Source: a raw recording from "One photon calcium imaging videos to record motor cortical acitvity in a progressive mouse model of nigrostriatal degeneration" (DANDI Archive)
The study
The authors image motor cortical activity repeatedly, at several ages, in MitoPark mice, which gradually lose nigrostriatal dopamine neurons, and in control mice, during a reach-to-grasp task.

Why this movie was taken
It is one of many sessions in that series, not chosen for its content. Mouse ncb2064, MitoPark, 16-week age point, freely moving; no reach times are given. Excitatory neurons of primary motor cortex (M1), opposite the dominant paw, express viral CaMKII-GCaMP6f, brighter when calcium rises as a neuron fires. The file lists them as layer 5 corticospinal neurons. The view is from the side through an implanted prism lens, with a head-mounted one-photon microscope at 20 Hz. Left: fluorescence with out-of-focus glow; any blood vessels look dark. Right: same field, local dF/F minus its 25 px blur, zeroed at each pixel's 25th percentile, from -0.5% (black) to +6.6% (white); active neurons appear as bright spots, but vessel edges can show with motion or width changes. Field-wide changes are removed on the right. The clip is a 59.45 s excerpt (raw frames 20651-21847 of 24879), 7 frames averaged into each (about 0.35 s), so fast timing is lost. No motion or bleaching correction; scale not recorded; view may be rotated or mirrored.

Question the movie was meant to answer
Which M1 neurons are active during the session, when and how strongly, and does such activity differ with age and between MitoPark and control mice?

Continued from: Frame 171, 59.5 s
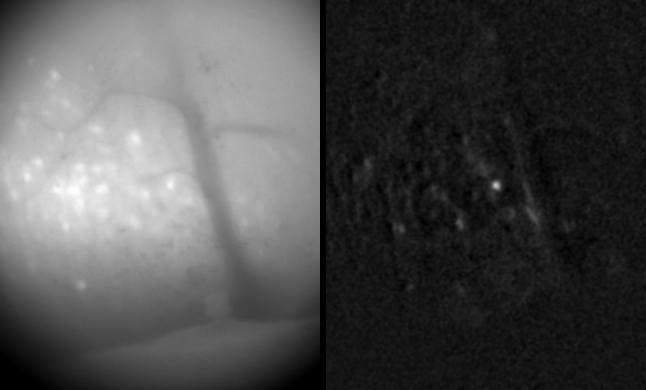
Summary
Excitatory M1 neurons, listed as corticospinal, admit calcium when they spike. GCaMP6f brightens with it, then dims as calcium is cleared. Throughout the minute strong activity stayed sparse: one or two cells dominated while others took short turns. The first neuron was strong at 0 s and recovered by about 11 s. The second brightened from 0.7 s and waxed and waned for about half a minute, was still well above baseline at 28.7 s, and was barely so by 33.6 s. Weaker cells overlapped most at 5.2 s, when about a dozen were up together. A neuron between the dense cluster and the large vessel, silent until then, burst repeatedly (33.9-40 s), followed by a cluster cell (peak 41.6-43.4 s). After a quiet spell around 51-53 s, a scattered group was recruited from 53.5 s, peaked at 54.6-57 s and faded, leaving one soma clearly active at 59.5 s. Thin processes, probably dendrites carrying back-propagating spikes, lit up with several strong cells. Rebounds after lulls require new calcium entry, probably from renewed spiking.

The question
Partly. The movie shows which cells were active and roughly when: the first and second neurons at 0 s, the second at 14.3 and 28.7 s, the bursting and cluster cells at 40.6 s, and one leading soma at 59.5 s. Some cells can be followed through separate bursts, such as one firing at 12.6, 16.1 and 47.2 s. Strength can only be ranked, because strong somata saturate the display, local subtraction removes shared changes, and the percentile baseline could hide near-constant firing. Spike counts cannot be read. Weak spots at 14.3, 40.6, 45.8 and 59.5 s are uncertain because the tissue moved. Links to reaching cannot be tested without behaviour times. Differences with age or between MitoPark and control mice are not answered at all by one animal at one age.

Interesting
1. The second neuron stayed far above baseline for about 30 s, with lulls and rebounds. Cells in a 16-week control recording also stayed up for about 18-24 s, so long elevation alone is not a disease sign. The final falls of the first and second neurons were smooth, with time constants of 3-4 s against about 0.5-1.8 s in several weaker cells, which suggests slow calcium clearance after a heavy load, perhaps with overexpression; gradually thinning spikes are not excluded. Other work reports reduced, not raised, intrinsic excitability of pyramidal-tract neurons in parkinsonian mice (PMC12036466). Follow this cell across sessions, compare controls, and record spikes with calcium.

2. Dendrite-like signals accompanied strong somatic activity and usually vanished first (0-0.7 s, 42.0-44.1 s, 55.3-56.7 s). Dendrites may clear calcium faster, as in visual cortex layer 5 neurons, where calcium signals decay more slowly in the soma (PMC6974354), or weaker signals may simply sink into noise sooner. I am fairly confident in the pattern, less so in the mechanism. Fast two-photon imaging of soma and dendrite, with decay times fitted, would test it.

3. Weaker cells overlapped more at 5.2 s than expected if each cell's activity were shifted randomly in time, with little tissue motion. The 53.5-57 s group, though more conspicuous, did not exceed that expectation. Shared input is therefore plausible for the first episode and open for the second. Synchronised behaviour video, motion-corrected traces and longer recordings would test it.

